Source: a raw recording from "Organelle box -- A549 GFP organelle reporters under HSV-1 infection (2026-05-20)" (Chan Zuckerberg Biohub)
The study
The archive films live A549 human lung adenocarcinoma cells, each well carrying one GFP-tagged organelle marker, either uninfected or given mCherry-tagged herpes simplex virus 1 (HSV-1) at MOI 3, on a spinning-disk confocal.

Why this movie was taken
It is one of 16 fields of infected well B2 with the GOLGA2 marker; 9 uninfected fields (well A2) share its layout and fixed contrast. It was not chosen for what it shows. Top left: GFP-GOLGA2, a Golgi apparatus marker (maximum projection, which may not span the cells' whole depth). Top right: label-free phase, one plane. Bottom left: the virus's mCherry, which fills infected cells, one plane. Bottom right: Hoechst (DNA), one plane. There are 8 frames, at 0, 3, 6, 9, 12, 15, 18 and 21 h after virus addition; 0.349 µm per pixel. Fluorescence is reduced in size and shown with gamma 0.7; the brightest parts can saturate. Bleaching, drift and focus are uncorrected. Cells can move, divide or detach unseen between frames, and fields of one well may overlap.

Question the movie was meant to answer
Over 21 h after virus addition, do the Golgi marker, cell shape, mCherry signal and nuclei change, and if so when and in which cells, compared with uninfected fields?

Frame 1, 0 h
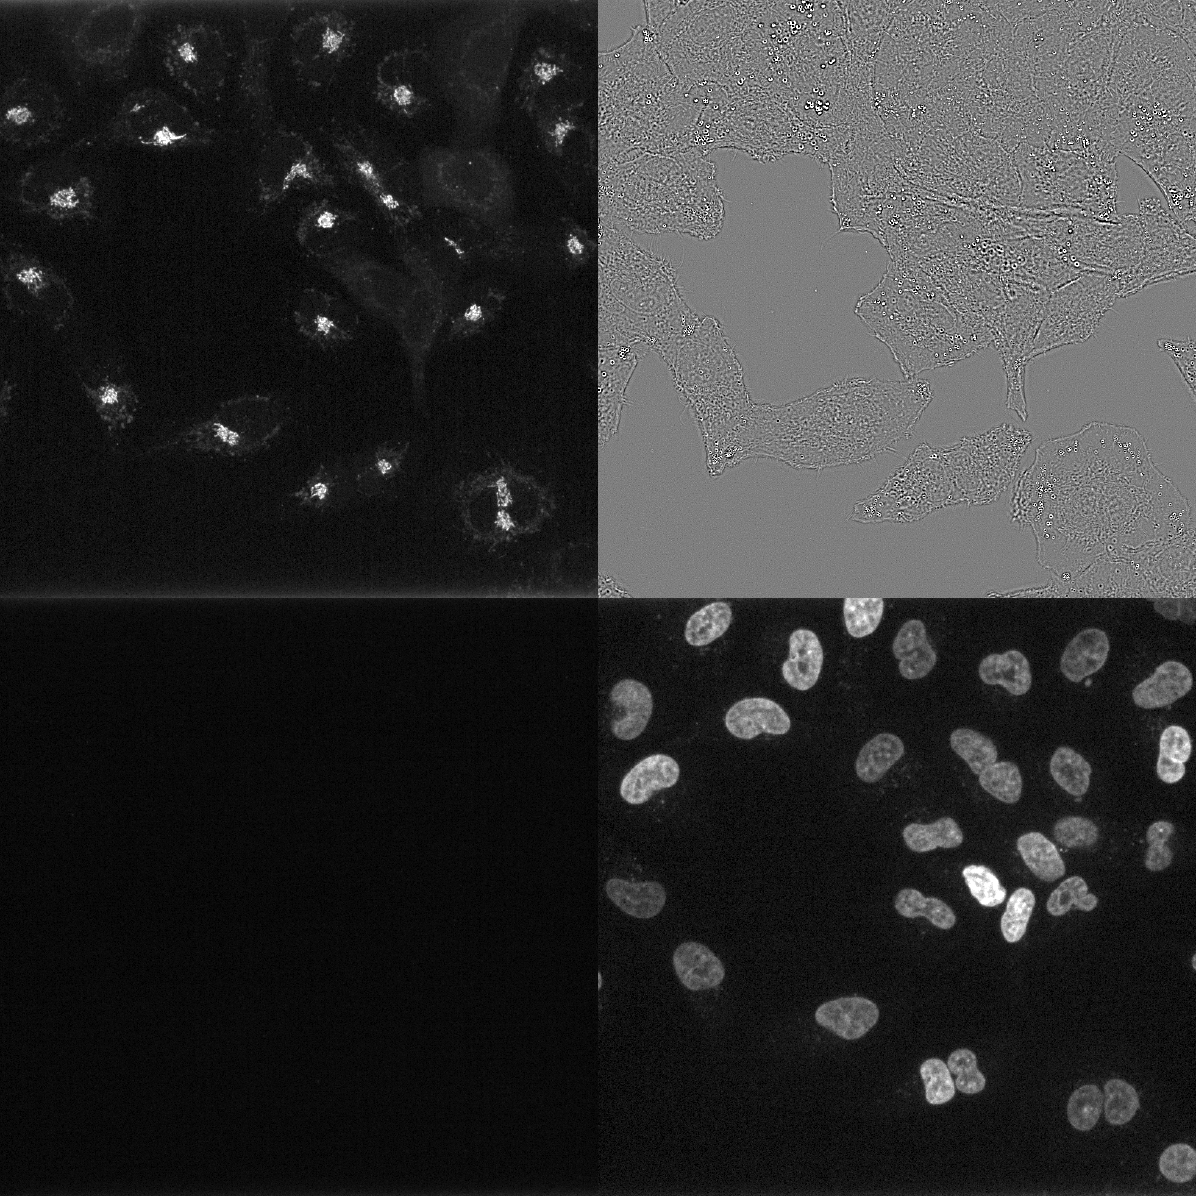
These A549 lung carcinoma cells are at the start of infection, with their secretory machinery still in its interphase arrangement. GOLGA2 (GM130) is a cis-Golgi matrix protein that helps tether vesicles and link stacks into a ribbon, which dynein normally gathers around the centrosome along microtubules. Accordingly, most cells hold one compact GOLGA2 cluster beside the nucleus, sometimes in a nuclear indentation, with fainter puncta around it. A few cells show only weak, diffuse GFP, probably reflecting uneven expression of the tagged protein. One broad cell near the sheet's edge appears binucleate, its Golgi lying between paired nuclei.

The cells are flat and spread, joined in a patchy sheet with open spaces. Their nuclei are oval, bean-shaped or lobed with textured chromatin, so irregular nuclear outlines predate any viral effect. No mCherry is detectable, as expected before viral gene expression; this says nothing about whether virions have bound or entered.

HSV-1 is known to send capsids to the nucleus along microtubules, replicate its DNA there, and use Golgi-derived and endosomal membranes for glycoprotein processing and envelopment. In other cells this can disperse the Golgi. At MOI 3 most cells should receive virus, so the experiment asks whether, and in what order, reporter expression, Golgi disruption, rounding and nuclear change follow.

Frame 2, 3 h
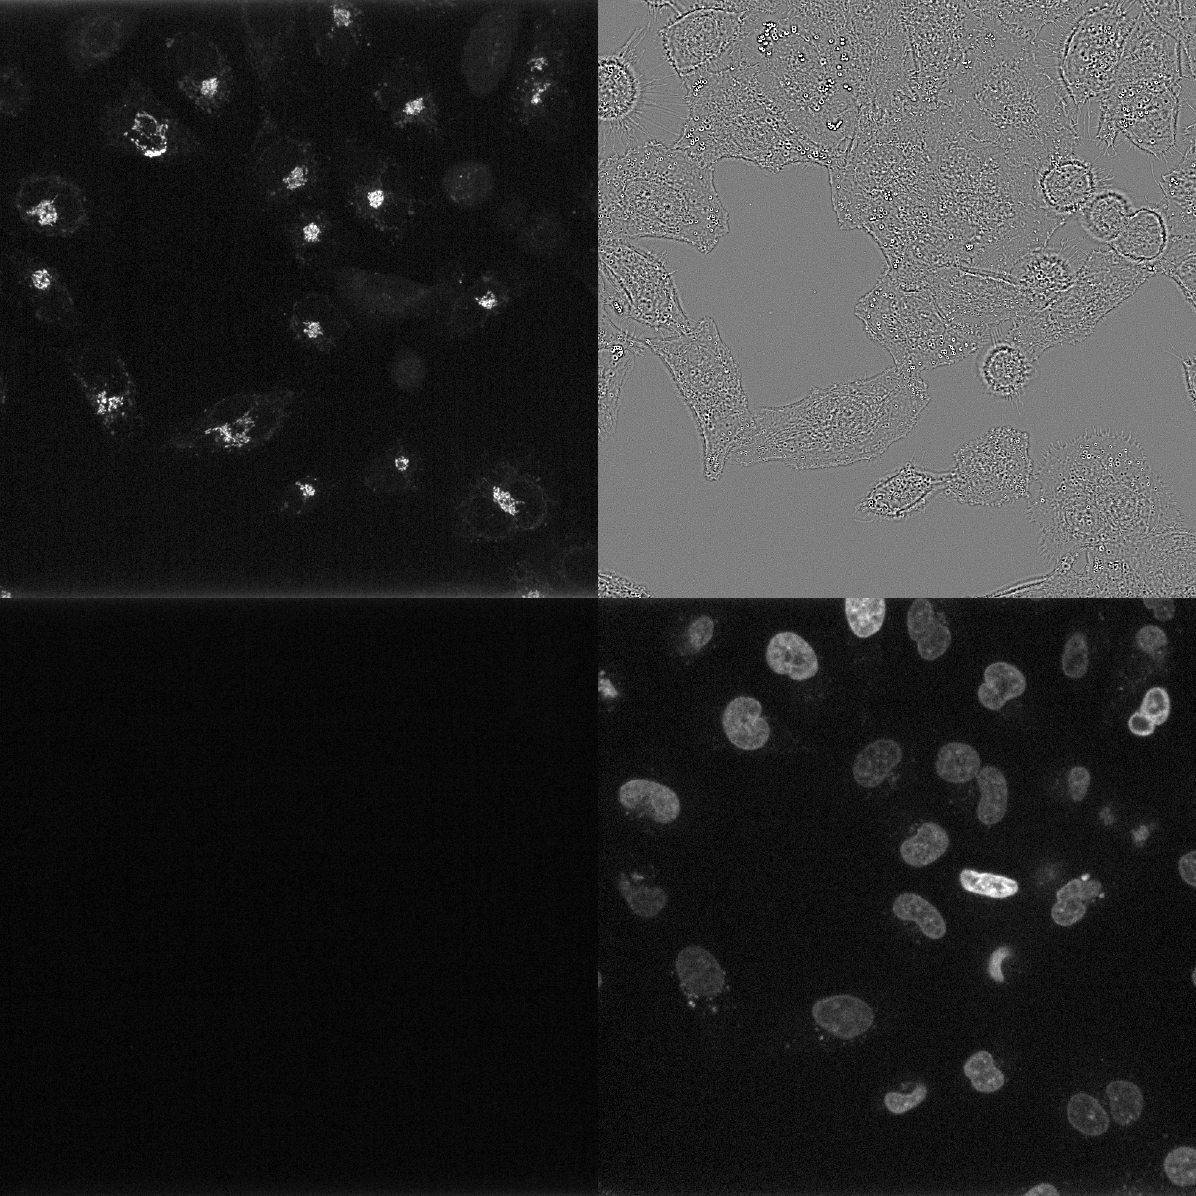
Several cells have pulled in and rounded while their neighbours stay spread, but no mCherry is detectable, so viral reporter expression has not visibly started. The rounding may be early virus-triggered cytoskeletal and adhesion change, division, or stress. Division is likely for the round cell at the sheet's left edge: it is anchored by retraction fibres, has clumped DNA, and its once-compact GOLGA2 is now diffuse, as in mitotic Golgi disassembly. Two touching round cells with small DNA masses may be recent daughters. In contrast, a weakly labelled tailed cell has rounded around a crescent nucleus, and two neighbours have separated to a thin bridge, one shrunken.

The Golgi is still mainly a compact juxtanuclear cluster. It has opened into a partial ring in one upper-left cell and loosened in another, too few to call virus-driven dispersal. One bilobed nucleus now has rim-concentrated chromatin, possibly early margination, although the single plane could contribute. The broad cell's Golgi remains between paired nuclei, supporting binucleation.

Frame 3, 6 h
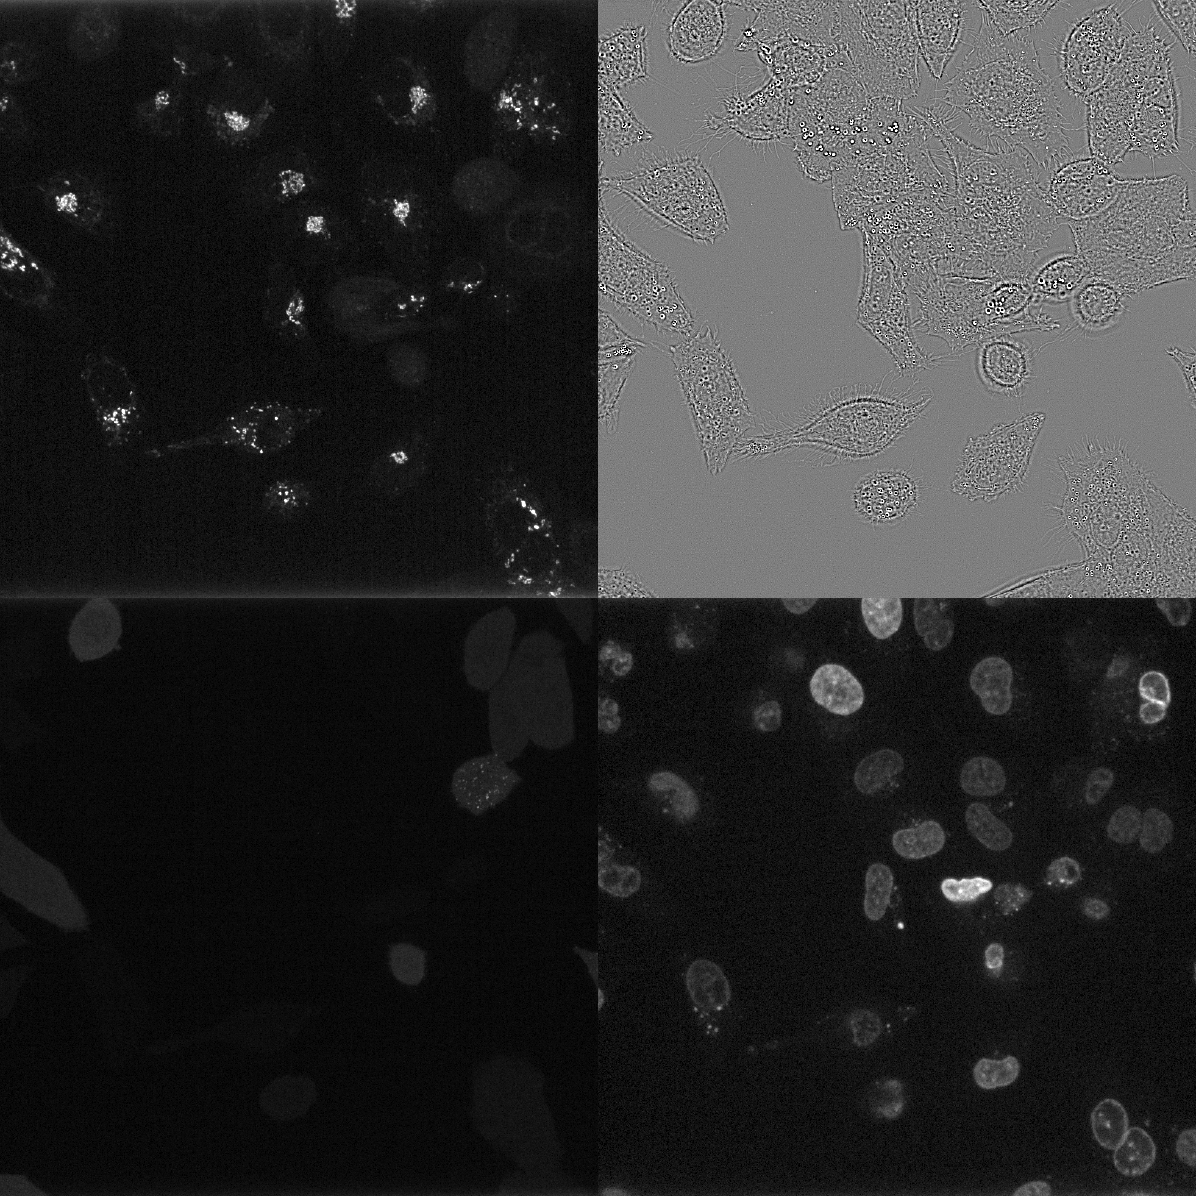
Viral gene expression has now become visible, but unevenly: mCherry fills a minority of cells and is bright in only some, probably reflecting differences in viral dose and timing of entry. The Golgi is breaking up mainly in these cells. GOLGA2 has scattered into separate puncta in the upper-right mCherry-positive cell and the broad binucleate cell, while most reporter-negative neighbours keep compact clusters. One cell has drawn into a spindle with trailing processes, a smaller nucleus and dispersed Golgi, although its mCherry is barely detectable, so dispersal need not await strong reporter signal. Lost microtubule anchoring or altered Golgi trafficking could explain it.

The 3 h rim-chromatin nucleus lies in a reporter-positive cell, and the binucleate cell's nuclei now also show brighter rims, supporting virus-driven margination. The rounded crescent-nucleus cell and the shrunken one are positive too, so their early rounding was probably infection-related. By contrast, the left-edge mitotic cell has been replaced by two small-nucleus cells with GOLGA2 puncta, and the touching round pair apparently respread, supporting division.

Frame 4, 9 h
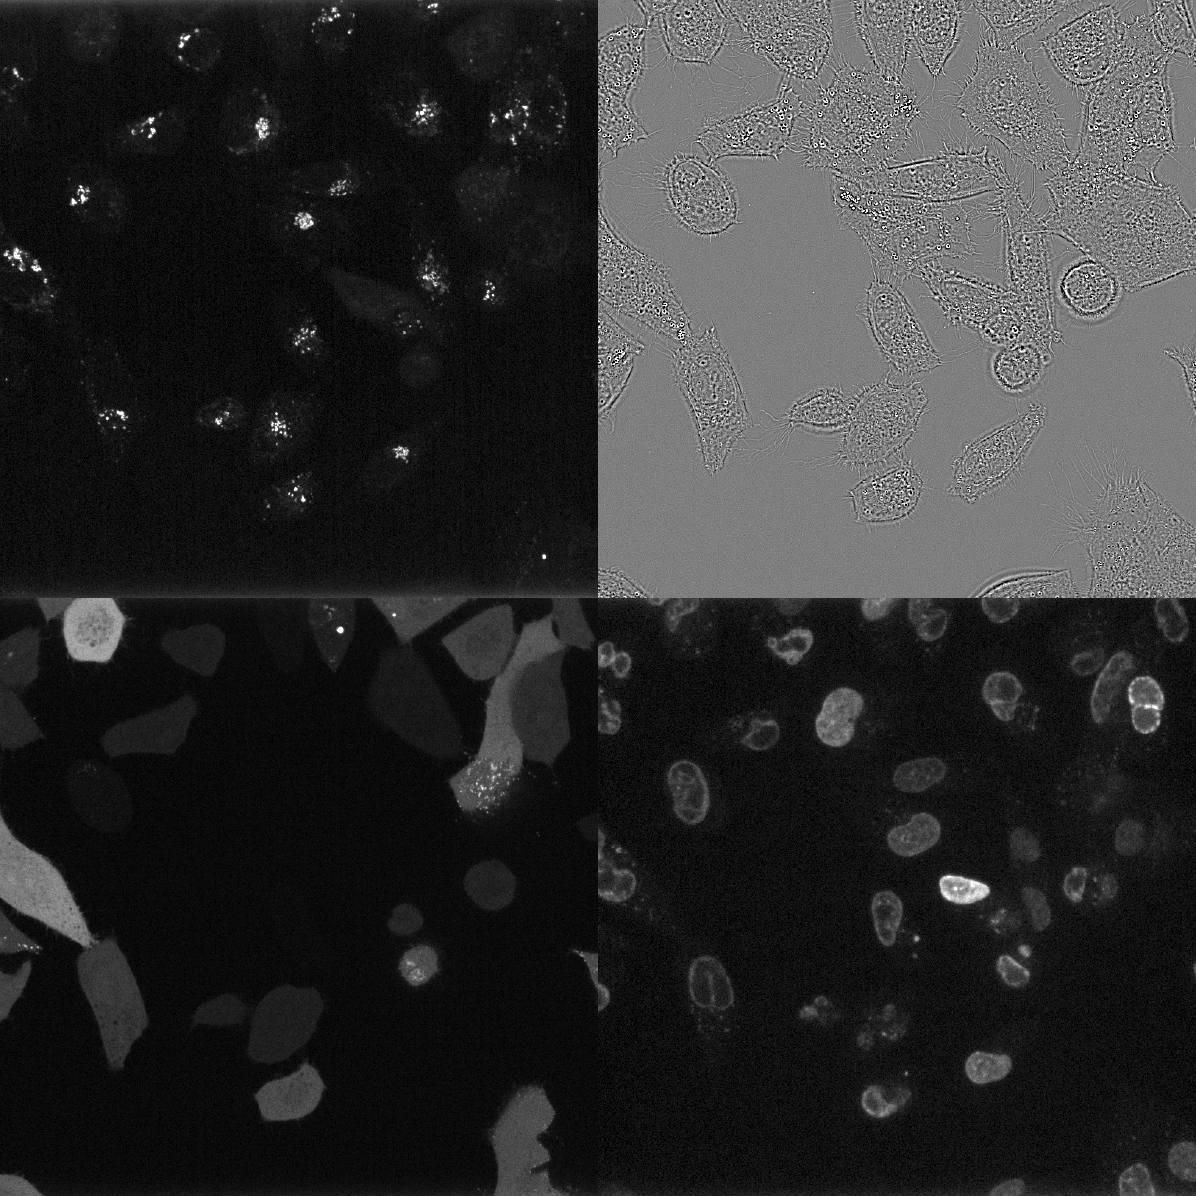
Infection has moved from a minority to most peripheral cells. Viral expression is accumulating in the early positives, such as the elongated left-edge cell and the upper-left rounded cell, and has newly appeared in many others. Several central cells remain reporter-negative, probably through lower dose or later entry. In the rounded cell, the nucleus is mottled and dimmer in mCherry, perhaps from replication compartments excluding it.

Nuclear remodelling is spreading too. Rim-concentrated chromatin, already detectable in the lower-left cell at 6 h when its mCherry was very faint, now also marks the very weakly positive upper-left oval cell and a central cell whose mCherry is only just above background. Margination therefore begins while the reporter is near its detection limit. In other cells it proceeds together with replication-compartment growth (PMC6832731). The central cell's GOLGA2, which had begun to open into clumps at 6 h, remains loosened, whereas a negative neighbour keeps a compact cluster.

The 6 h spindle cell appears replaced by two weakly positive cells, each with clustered GOLGA2 and fragmented or multilobed DNA. Abnormal division is possible, though a cell may have migrated in; its earlier Golgi dispersal therefore cannot be assigned confidently to virus. The broad binucleate cell's GOLGA2 is nearly gone from view, but it may have shifted partly out of the field.

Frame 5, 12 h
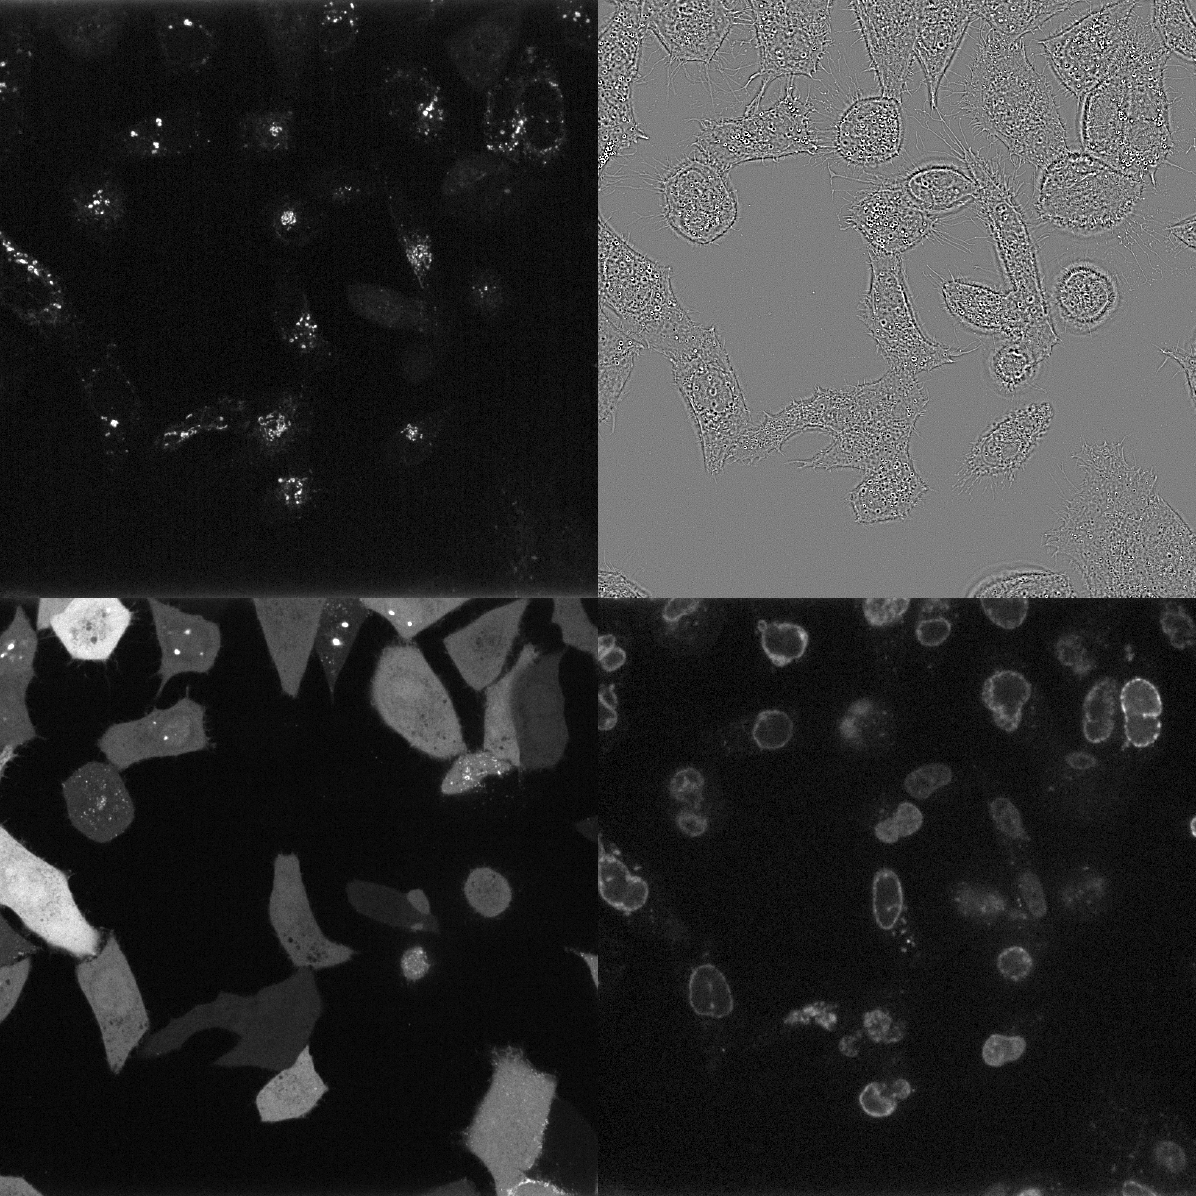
Viral expression is now accumulating in most cells. The central cell that carried a chromatin rim and only a trace of mCherry at 9 h is now clearly positive with a sharper rim, so margination and reporter output are rising together there. A few central cells remain negative.

The Golgi ribbon is losing its single juxtanuclear focus in many positive cells. GOLGA2 lies in strings beside the left-edge cell's nuclei, encircles a nucleus at upper right, and has faded to a faint ring in an upper-left cell. Altered microtubule anchoring could cause this: in Vero cells the viral protein ICP0 dismantles the microtubule network (PMC2882321). Weaker signal may also reflect marker loss or bleaching. One negative central cell keeps a compact cluster, but a contracted one touching it has almost lost its GOLGA2 focus from view with no detectable mCherry.

mCherry foci, present in a few upper cells at 9 h, have multiplied near nuclei, possibly reporter aggregates or tagged viral-protein accumulations. The weakly positive lower pair has respread into contact with nearly equal mCherry; each keeps its own GOLGA2 group and DNA, so close apposition of two cells is likelier than fusion. Some reporter-negative cells have contracted too: the upper-central cell has rounded, and a broad cell at the right has pulled back, leaving retraction fibres. Rounding alone does not identify infection.

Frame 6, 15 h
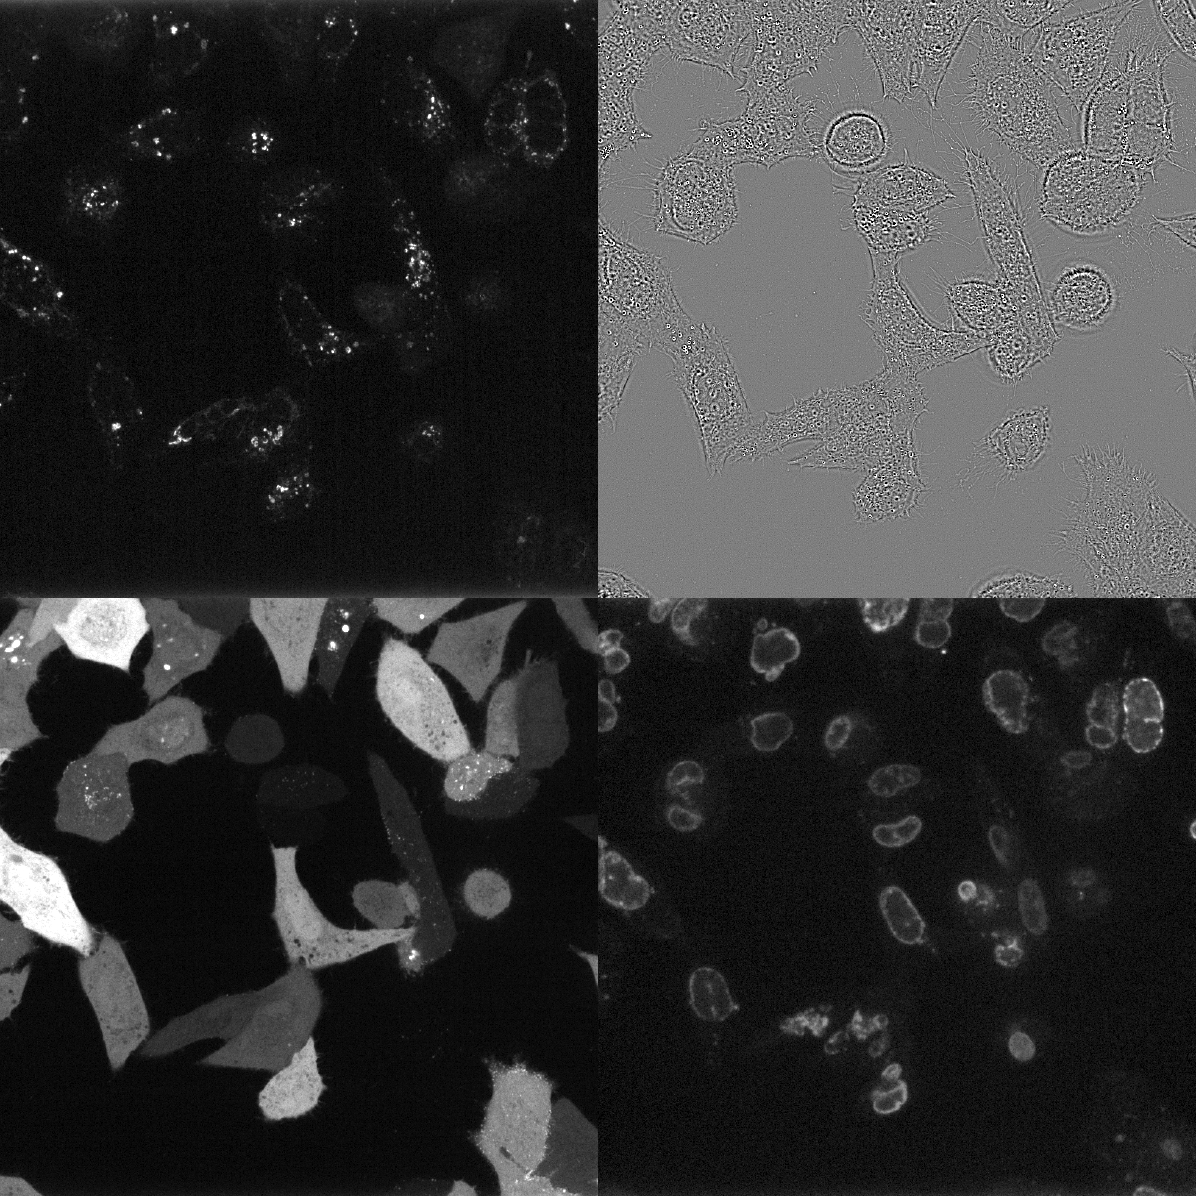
Infection has now reached most of the late-responding central cells: very faint mCherry fills the touching central pair, and weak signal fills the long narrow cell. Both nuclei of the pair lacked rims at 12 h; they have now acquired them, sharply in the lower one, while the reporter is barely detectable. Margination and first reporter signal thus arrive within the same interval, and both come well before strong expression. Lower dose or secondary spread could explain the delay.

The Golgi is dispersing further. GOLGA2 now encircles the nucleus of the lower-left cell and strings around the central branching cell's nucleus, surrounds the lower pair's fragmented DNA and trails along the long cell. Loss of centrosomal gathering of Golgi membranes is plausible. The upper-central cell, already round at 12 h, has turned positive; its GOLGA2 has split into a few puncta that still sit together, so rounding came before dispersal there.

The small round cell beside the long one has flattened against it, with a smaller, irregular nucleus, nearby DNA fragments and a bright mCherry focus. It may be damaged, but its cell body persists. One contracted lower-right cell shows only a few mCherry specks, although its Golgi is dimmer and looser. The lower pair's two cells now differ in mCherry, showing that their cytoplasms are separate.

